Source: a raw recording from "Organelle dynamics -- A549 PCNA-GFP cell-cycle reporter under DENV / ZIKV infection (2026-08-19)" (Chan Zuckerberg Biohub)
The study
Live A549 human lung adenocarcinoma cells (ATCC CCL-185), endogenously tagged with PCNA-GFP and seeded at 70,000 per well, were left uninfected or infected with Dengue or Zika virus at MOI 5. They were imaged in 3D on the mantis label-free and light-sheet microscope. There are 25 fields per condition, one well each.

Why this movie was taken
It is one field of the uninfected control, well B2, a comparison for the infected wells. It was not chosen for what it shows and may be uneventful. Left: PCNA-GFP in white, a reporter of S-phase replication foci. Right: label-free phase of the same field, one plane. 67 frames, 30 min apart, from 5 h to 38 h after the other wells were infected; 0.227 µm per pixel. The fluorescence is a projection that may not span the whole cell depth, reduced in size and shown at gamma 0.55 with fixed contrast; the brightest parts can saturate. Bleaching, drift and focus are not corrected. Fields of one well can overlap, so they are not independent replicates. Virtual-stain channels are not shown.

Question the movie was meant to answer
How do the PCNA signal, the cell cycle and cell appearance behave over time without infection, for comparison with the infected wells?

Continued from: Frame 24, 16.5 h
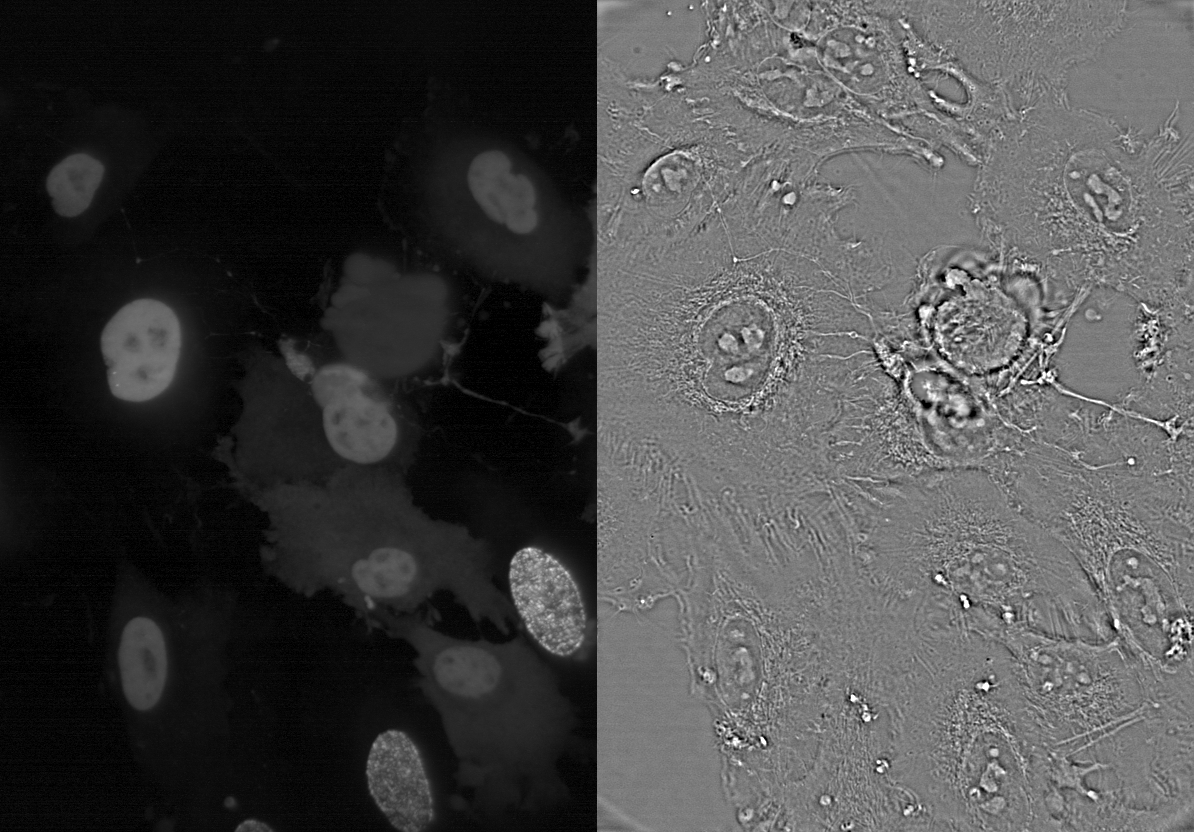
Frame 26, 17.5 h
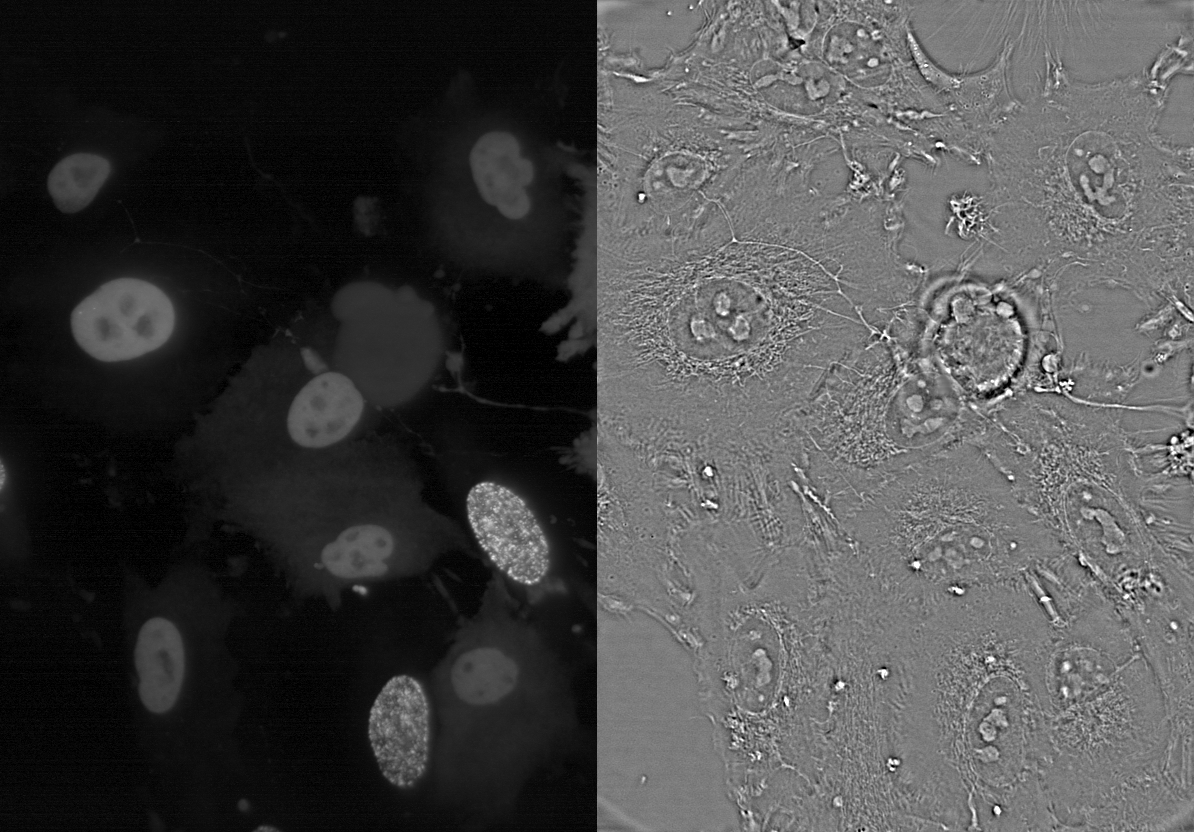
The upper central cell is still held in mitosis at least 2 h after losing its nuclear outline, while the first divider went from rounding to re-spreading in under 2 h. Its large lobes shrink to a smoother sphere by 17.5 h, and PCNA stays spread through it with no daughters visible. Slow chromosome alignment could keep the spindle checkpoint active, but no chromosome marker can test that.

The compact cell is lost from view. At 16.5 h its PCNA-rich body still lies over the edge of a neighbour's nucleus; by 17.0 h that PCNA is gone, and only a small PCNA-filled scrap is left beside the mitotic sphere. It has probably broken down or lifted out of the imaged depth. The flat cell uncovered there, with its oval nucleus and nucleoli, is the migrating daughter of the 10.0 h division, still in G1.

The right-hand nucleus keeps dense, bright foci after at least 10 h in S; the lower one is also still replicating. The newest daughters remain in early G1 without foci. The lingering probable G2 nucleus keeps two pinpoint spots as it turns, about 10 h after its main replication ended.

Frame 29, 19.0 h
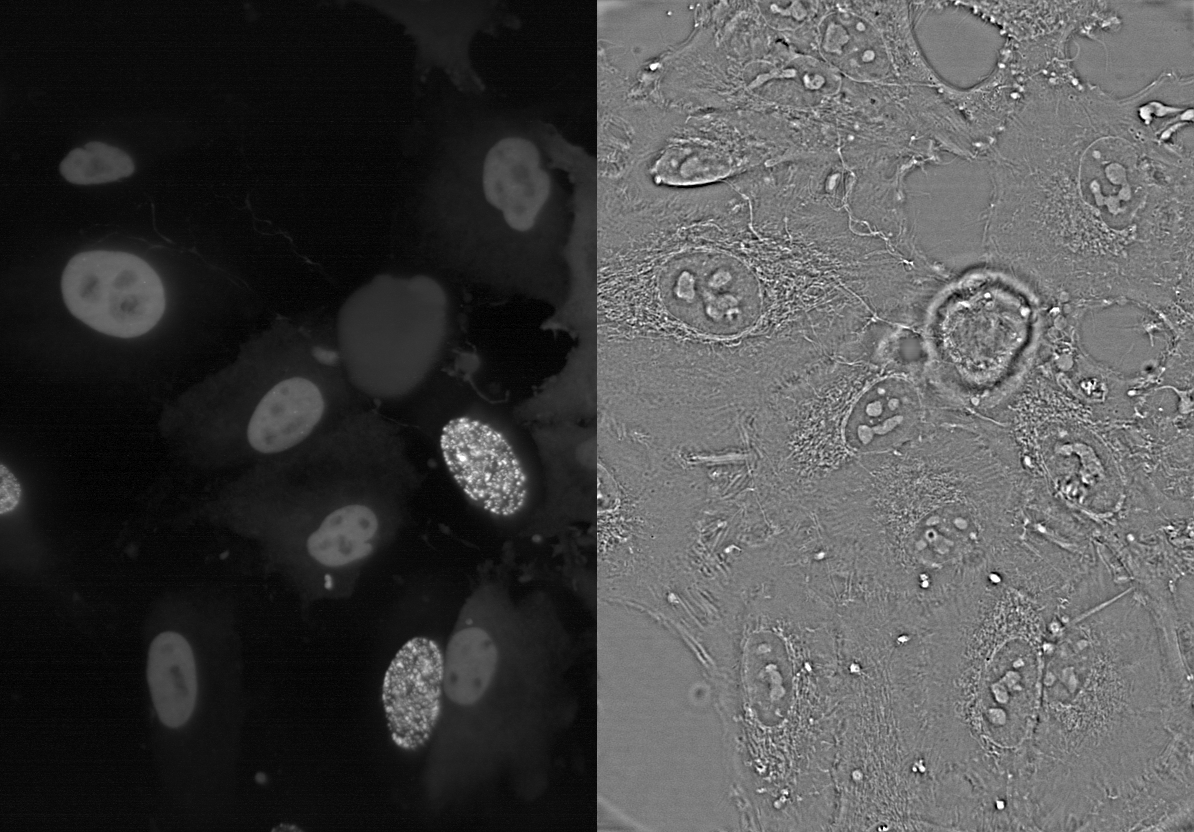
The upper central cell stays held in mitosis, now at least 3.5 h after losing its nuclear outline. It remains a sphere with PCNA spread throughout and no cleavage. Single blebs form and change at its margin by 18.5 and 19.0 h, so its cortex is still active. This favours a prolonged checkpoint delay, though damage is also possible.

The two cells on the lower right advance through S phase. Their fine PCNA foci merge into fewer, larger, brighter clusters, most clearly in the upper one by 19.0 h. Replication has probably moved into larger, later-replicating domains, after at least 11.5 h of S in that nucleus.

The older daughter under the mitotic sphere moves its nucleus away and stays flat with clear nucleoli; PCNA is still diffuse apart from possible pinpoints at 19.0 h, too faint to call S-phase entry. The newest daughters remain in G1 without foci. The bright speck travels with the margin of one of them, consistent with a retained midbody remnant. In the lingering probable G2 nucleus the two pinpoint spots last to 18.5 h and fade by 19.0 h.

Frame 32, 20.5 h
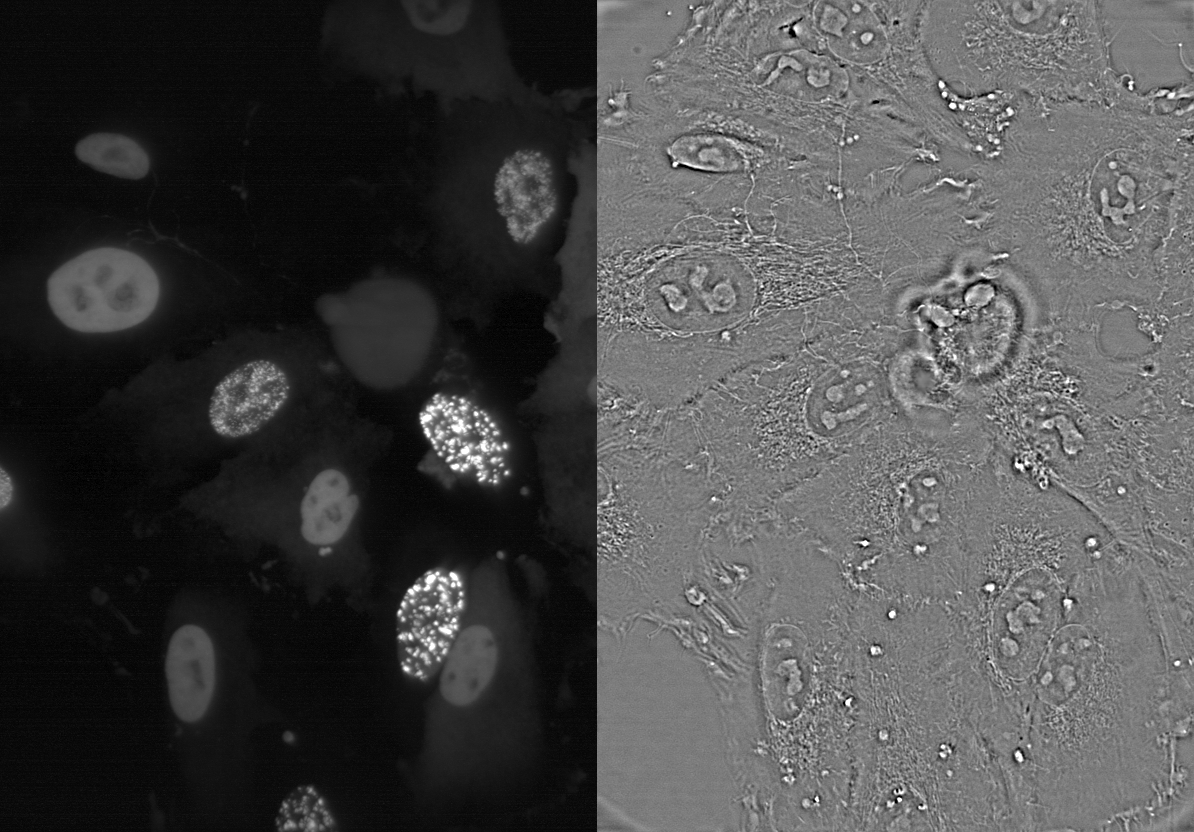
Two sister cells cross from G1 into S phase almost together, about 9.5 to 10 h after the division that produced them at 10.0 h. In the lower sister, the flat cell below the mitotic sphere, the doubtful pinpoints persist at 19.5 h, spread through the nucleus by 20.0 h and become distinct fine foci by 20.5 h. They were therefore probably the first replication sites, after which many origins fired within about an hour. The upper sister, at the upper right, changes in the same way, from diffuse to mottled at 19.5 h, then granular. They moved apart in between, so a shared local signal is a less likely cause than a state inherited from their mother.

Meanwhile the two lower-right nuclei move deeper into S: their foci become fewer, larger and brighter, suggesting clustered replication of later domains. The upper one has now spent at least 13 h in S.

The mitotic cell remains undivided at least 5 h after losing its nuclear outline. Its blebs enlarge by 20.5 h, so arrest looks more likely, though PCNA is still retained throughout. The other central cells show no foci; the lingering G2 nucleus is now evenly diffuse. At the top, a cell spreads into the gap, bringing its nucleus into view.

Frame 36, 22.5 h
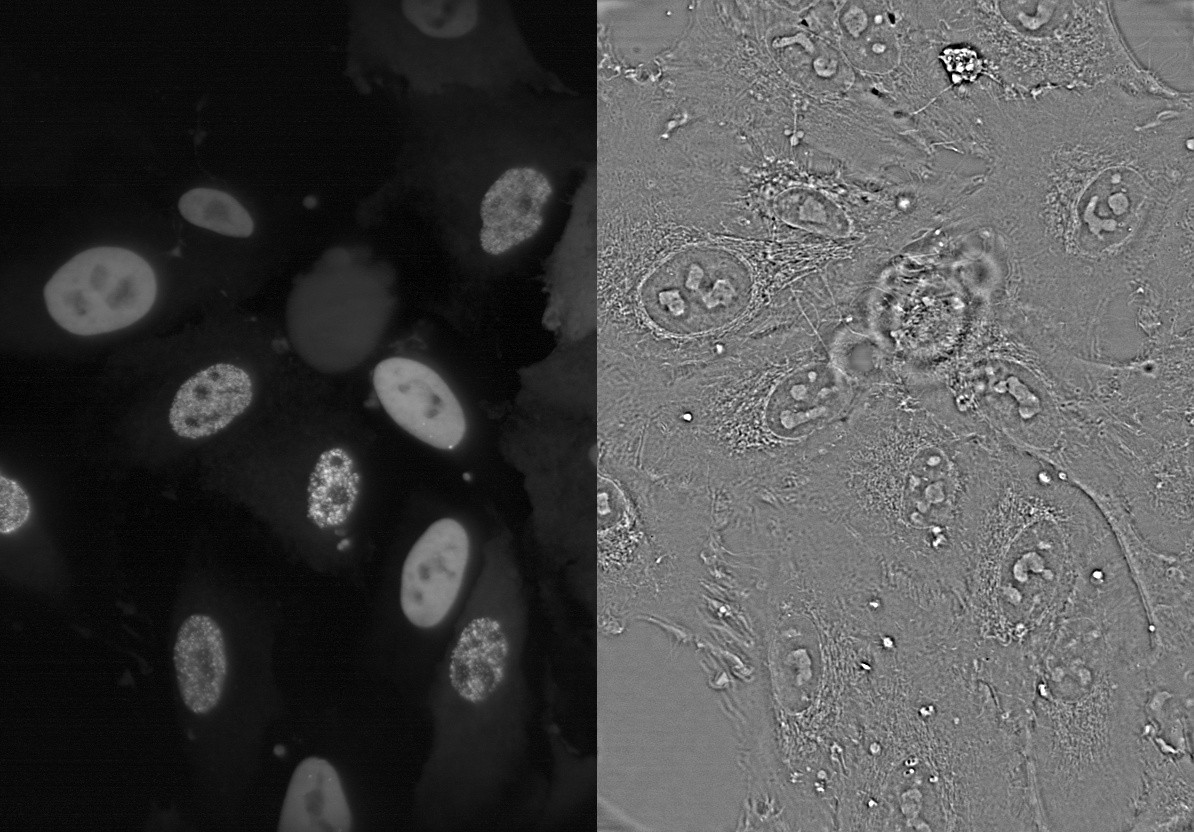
Replication ends in three cells and begins in three others. In the lower of the two right-hand S-phase nuclei, large clusters shrink to a few edge spots by 21.0 h; the upper follows by 21.5 h and the bottom-edge nucleus by 22.0 h. PCNA is probably unloaded as the last late domains are copied, returning to the nucleoplasm. All three now appear to be in G2, the upper one after at least 13.5 h of S phase. The two fully visible ones carry brighter diffuse PCNA than the neighbouring nuclei did before S phase, a useful G1/G2 clue here.

The central nucleus goes from diffuse PCNA at 21.5 h to many fine foci at 22.0 h, and the two lower nuclei follow by 22.5 h, as origins fire. The central nucleus and the lower right-hand one are the two daughters of the 15.5 h division, so these sisters start S within about half an hour of each other after a G1 of 6.5 to 7 h. The lower left-hand one is unrelated to them: it crawled in from the left edge and has been in G1 for at least 11 h. Earlier entrants keep fine foci.

The mitotic cell is still blebbing and undivided after at least 7 h, strengthening the case for arrest.

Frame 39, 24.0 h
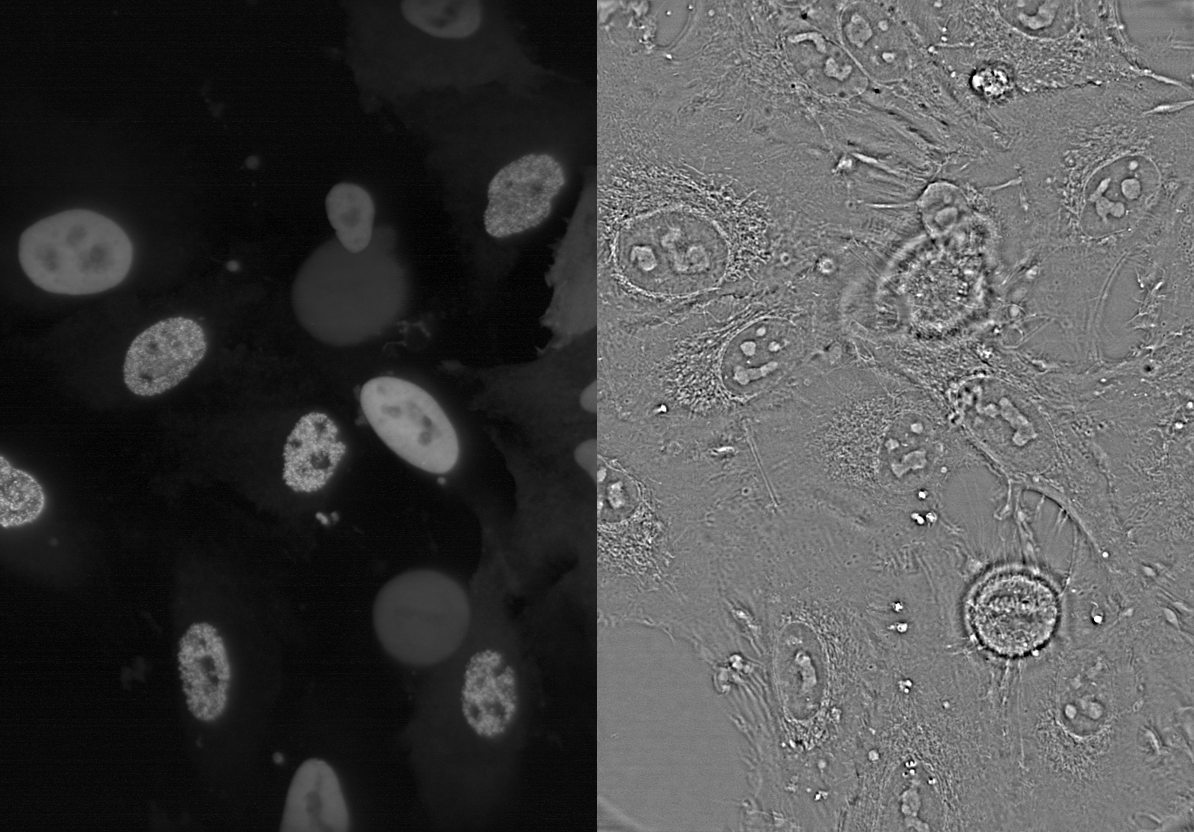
The lower of the two right-hand cells that left S phase enters mitosis, confirming that it was in G2. Its nucleus is still a smooth oval at 23.0 h. By 23.5 h the cell has narrowed and the nucleus is indented, and by 24.0 h it is a sphere on retraction fibres with PCNA spread throughout, so the nuclear envelope has broken down. A band across its middle in phase is probably chromosomes gathering at the plate. With only edge spots left at 21.0 h, its G2 lasted roughly 2.5 to 3 h; its upper neighbour remains in G2.

The two lower nuclei that entered S together keep step, with clearer foci by 23.0 h. The other recent entrants also stay densely speckled, so none has reached the sparse late pattern.

The older mitotic sphere still blebs, undivided after at least 8.5 h. A small cell with dim, diffuse PCNA, perhaps in G1, crawls up to it; its nucleus narrows there, possibly from being squeezed.

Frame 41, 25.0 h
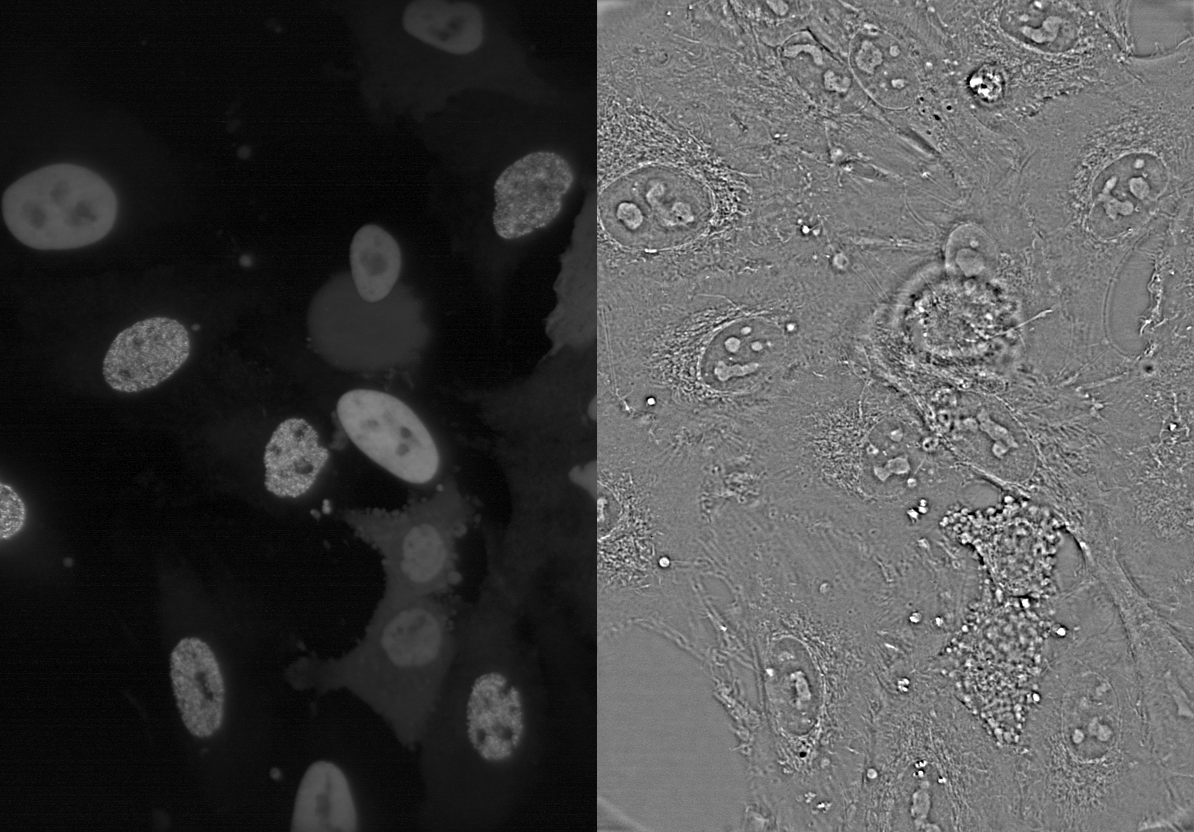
The mitotic cell on the lower right divides, and its daughters quickly rebuild their nuclei. By 24.5 h it has split into two bodies on either side of the former midline band, which supports calling that band the metaphase plate. Both daughters are covered in blebs and already show faint PCNA in their nuclei. By 25.0 h the nuclei are distinct, with PCNA above cytoplasmic levels, so nuclear import has resumed, while the cells spread but keep their knobbly surfaces. From an intact nucleus at 23.5 h to two daughters took about an hour, against at least 9.5 h for the older sphere, which remains undivided with PCNA spread throughout.

The small cell's pinched nucleus returns to an oval by 24.5 h, so its deformation was reversible, as expected if squeezing eased.

The upper G2 neighbour stays diffuse about 3.5 h after leaving S phase. The S-phase nuclei remain densely speckled, with none yet in the sparse late pattern.

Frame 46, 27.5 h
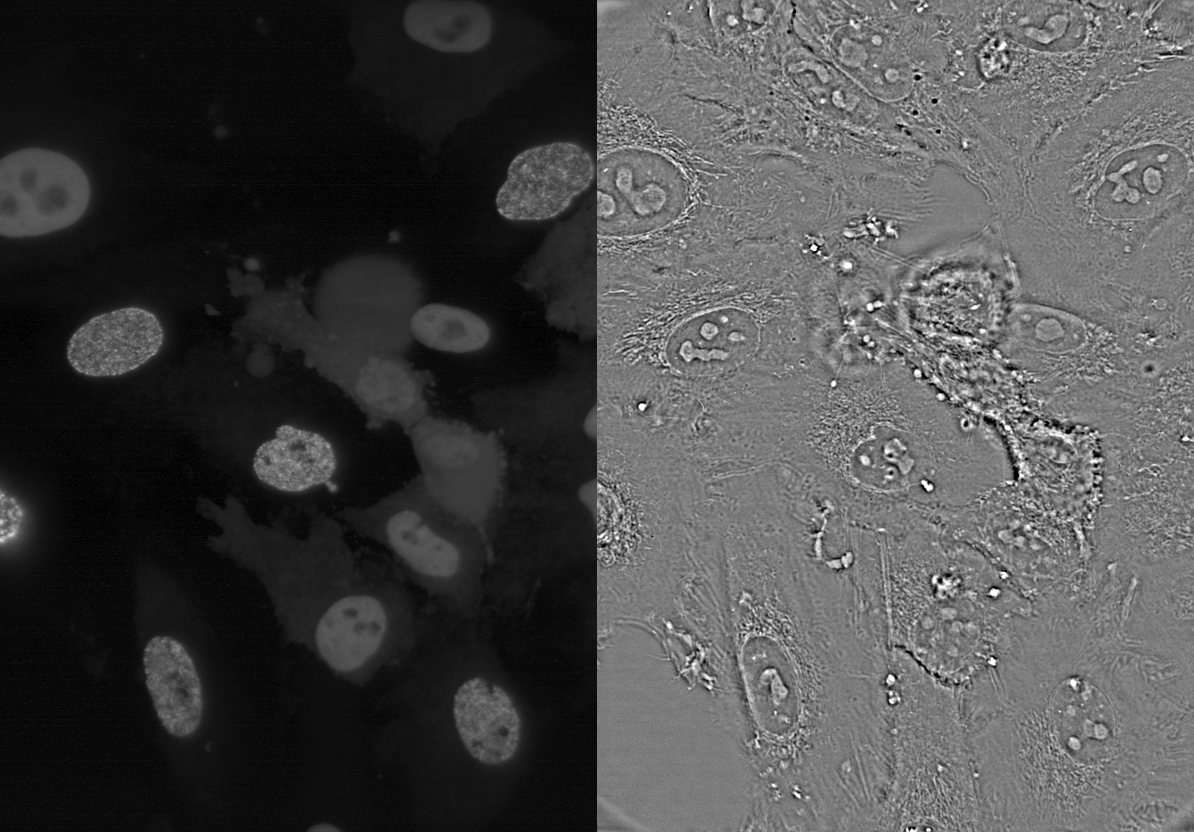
The right-hand G2 cell divides at last. It draws in its margins by 26.0 h with its nucleus intact, and by 26.5 h it is a sphere with PCNA throughout, crossed by a PCNA-poor band that is probably the metaphase plate. Two bodies are present by 27.0 h. By 27.5 h both are flattening and PCNA-enriched nuclei are faintly reappearing in both, more clearly in the upper one. Its G2 lasted about 4.5 to 5 h, after at least 13.5 h of S. The upper daughter sends a PCNA-filled process past the old sphere, which widens into a ruffled sheet as it re-spreads.

The 24.5 h daughters go further into G1: blebs become sheets, nucleoli clear and nuclear PCNA rises. The lower one extends a broad, fringed lamella.

The older sphere remains undivided after at least 12 h, although a division beside it finished normally, so the delay is specific to that cell. The small cell slides past it with diffuse PCNA. The S-phase nuclei stay densely speckled.

